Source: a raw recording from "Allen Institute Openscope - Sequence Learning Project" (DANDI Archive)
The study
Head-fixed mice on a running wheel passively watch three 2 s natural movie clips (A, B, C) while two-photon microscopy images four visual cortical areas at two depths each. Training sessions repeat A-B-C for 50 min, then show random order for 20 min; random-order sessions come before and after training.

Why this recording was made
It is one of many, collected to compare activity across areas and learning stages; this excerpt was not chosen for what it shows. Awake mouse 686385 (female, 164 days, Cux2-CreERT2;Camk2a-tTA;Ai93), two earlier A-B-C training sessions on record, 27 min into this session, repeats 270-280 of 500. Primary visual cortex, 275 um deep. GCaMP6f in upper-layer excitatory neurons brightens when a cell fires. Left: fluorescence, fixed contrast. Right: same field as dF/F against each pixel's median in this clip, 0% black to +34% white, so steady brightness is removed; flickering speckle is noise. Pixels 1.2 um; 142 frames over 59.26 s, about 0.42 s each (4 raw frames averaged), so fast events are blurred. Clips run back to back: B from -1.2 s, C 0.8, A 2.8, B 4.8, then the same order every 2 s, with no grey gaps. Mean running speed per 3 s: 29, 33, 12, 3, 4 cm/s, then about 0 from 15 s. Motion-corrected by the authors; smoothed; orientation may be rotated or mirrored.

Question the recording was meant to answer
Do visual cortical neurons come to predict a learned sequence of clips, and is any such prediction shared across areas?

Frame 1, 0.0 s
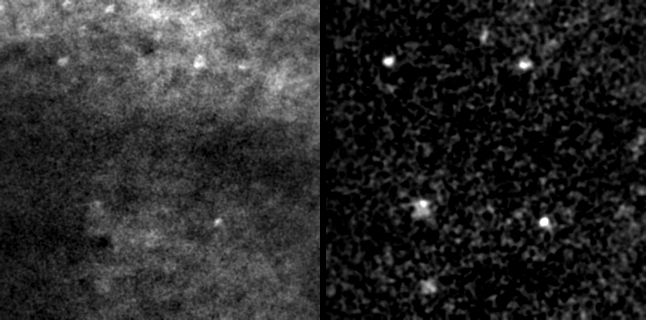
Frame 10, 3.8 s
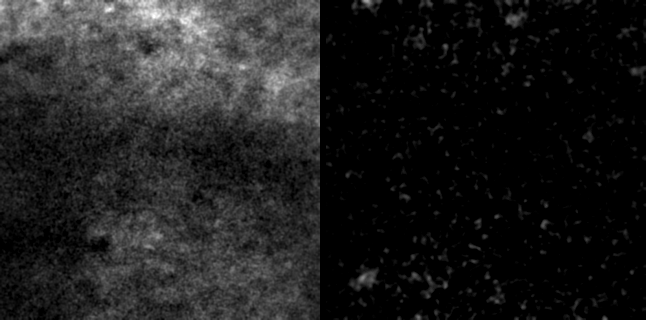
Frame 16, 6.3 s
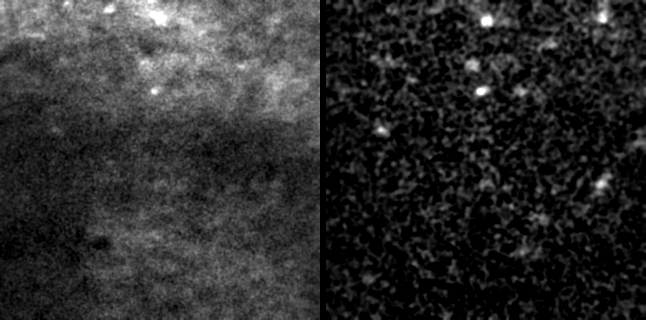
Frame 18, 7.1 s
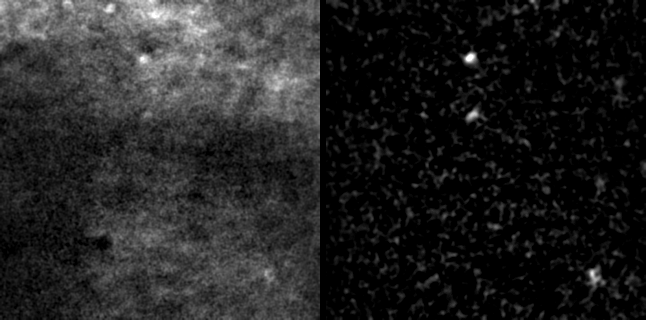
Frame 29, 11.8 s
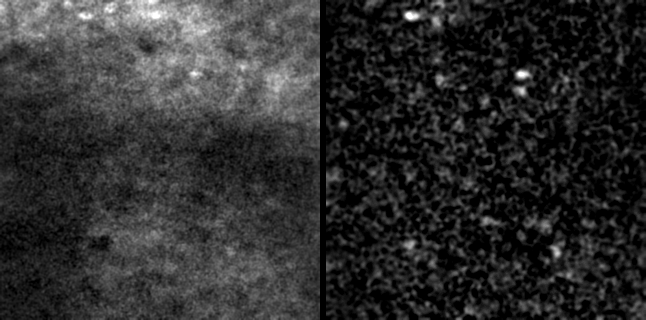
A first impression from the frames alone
The set of clip-locked cells changes partway through, although the clips are identical. Seen: the mid-B cell shows some signal in B at 0.0, 5.9, 11.8, 17.7 and 24.0 s, then gives no clear B response. The top cell crosses A-to-B at 10.9, 16.8 and 22.7 s, then is silent there. The upper right cell fires late in A at 16.4 and 22.7 s, but its later clear bouts are late in C. From about 42 s other cells take over: the shadow-margin cell fires in three successive B passes and the upper-left cell in three successive C-to-A changes. Inference: gains of several cells may shift together over about 20 s, perhaps with arousal settling after running stopped near 15 s, or with slow adaptation. A slow focus drift would also exchange cells. The grouping was noticed after the fact, in a handful of cells.

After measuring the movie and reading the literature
Visual cells answer repeated clips in short bouts
While a mouse watched the same 6-second film loop ten times, 13 of 17 testable visual-cortex cells answered their moment in the film in neighbouring loops more often than their own chance level, but most cells answered in both halves of the minute and no joint switch of the set of cells could be shown.

The tests this claim most needs could not be run: pupil, gaze, axial position and the other 490 passes were not available. The test for a joint change was run and came out against it or undecided, and the idea of one set of cells replacing another also failed as a general pattern.

Over ten identical passes the five named cells mostly behave as described. The mid-B cell answers five passes and stops; the top cell answers three consecutive A-to-B changes and stops; the shadow-margin and upper-left cells answer three consecutive passes near the end. But both late cells had answered once before at the same phase, and the upper-right cell fired in late C early and late, losing only its late-A response. Of 17 testable sites, 13 answered in both halves of the clip, 4 only early and none only late, which independent shifting of each cell's passes also gives (p=0.26).

What remains is clustering in time. Hits fall in neighbouring passes in 29 pairs against 19.7 expected; 13 of 17 sites exceed their own chance (p=0.003), at every threshold and window tried. Similarity of clip-locked activity falls with separation, also without adjacent passes (p=0.008), without the named cells (p=0.042), and from 18 s on with the mouse still (p=0.049). The last two are marginal.

Three of four fixed-order movies show bouts, one weakly (other6) and one not at all (other2). The lag decay beyond adjacent passes is significant in none of the other three. A random-order PM movie shows same-clip decay (p=0.02).

Sharing across the field is not found in the main movie (p=0.15; 0.29 with lag removed). A planted block in three quarters of cells would be seen in 95% of runs, in half of them in only 48%. So a field-wide switch is unlikely, but one in a minority of cells is open. One other movie (other3) does share its structure, without relation to speed or texture.

Focus drift is small and does not predict similarity (p=0.49), nor significantly does running difference (p=0.11). Cells also tend to fire outside their window in hit passes (0.17 vs 0.08, p=0.041), so general excitability of the cell may be what fluctuates. The cause is untested.

The nearest opened work, PMC9481246, measures similarity between movie repeats and ties it to behaviour; PMC8397750 describes time-stable episodes of unstable gain. The bouts over neighbouring 6 s passes are a small addition, in a few tens of cells per movie.

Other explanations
1. Joint arousal or behavioural state change in part of the cells. About 22%. For: running stopped near 15 s; best split p=0.033; limited power below half the cells. Against: speed difference does not significantly predict similarity beyond lag (r=-0.33, p=0.11); decline persists from 18 s on, when still; sharing p=0.15-0.29. Pupil cannot be tested.
2. Gaze shift. About 8%. Could exchange cells and reverse; cannot be tested here.
3. Slow focus drift as main cause. About 5%. For: texture falls from 0.936 within pass to 0.924 at lag 9, about a 0.8 px sideways equivalent. Against: texture does not predict similarity beyond lag (r=0.16, p=0.49); quiet brightness of the five cells does not follow their responses; one pass takes the mid-B cell from largest response to none. No axial estimate is available.
4. Trial noise plus selection afterwards, or processing. About 5% for the bouts; likely for the tidy early/late handover, since 13 of 17 sites fire in both halves.

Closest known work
Nearest opened: PMC9481246 (Sadeh & Clopath 2022; passages). Same: similarity between single repeats of a natural movie in mouse V1, within and between blocks, strongly related to pupil and running. Differs: spikes, 30 s movies, behaviour as the main factor. Left as new: only that hits of single cells cluster in neighbouring passes of a 6 s loop.
PMC8397750 (Xia et al. 2021; passages): movie responses as time-stable episodes with unstable gain over weeks; within-session variation called largely stochastic, where here there are runs.
PMC9731438 (passages): cites drift over minutes and within sessions in Allen movie data (its ref. 11); own analysis across days.
PMC8397766 (Marks & Goard 2021; passages): drift to movies over weeks, not explained by eye movements or arousal.
PMC10619982 (passages): movie-fields; mentions drift only as a control.
Deitch et al. 2021: cited in checks, not found or opened; that it shows decline across successive repeats is from memory.

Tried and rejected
- Processing: averaging 4 frames (0.42 s), smoothing and 8-bit contrast cannot link passes 6 s apart. The clip-median baseline affects only the right panel; my traces use the left, but also subtract their own clip median, which shifts all passes alike. Excerpting to 10 passes can make a slow fluctuation look like a one-way switch; this cannot be excluded, as the other 490 passes were not seen.
- Shift, splice, brightness, saturation: shifts 0.05 px or less by pass, mean stable to about 2%, no duplicate frames, 0.03% saturated.
- False peaks: 0 negative vs 113 positive in main.
- Duplicate sites: removed; split-half sharing p went from 0.047 to 0.15.
- Calcium decay across passes: deconvolution and lag>=2; the lag effect survives, split p=0.06-0.28 by null.
- Chance locking: 15 of 110 sites at p<0.02 vs 2.2 expected.
- First run test let windows wrap around the fold; redone without.
- Other4 as clean replicate: rejected.
- The last print of a check failed; its missing number is not used.

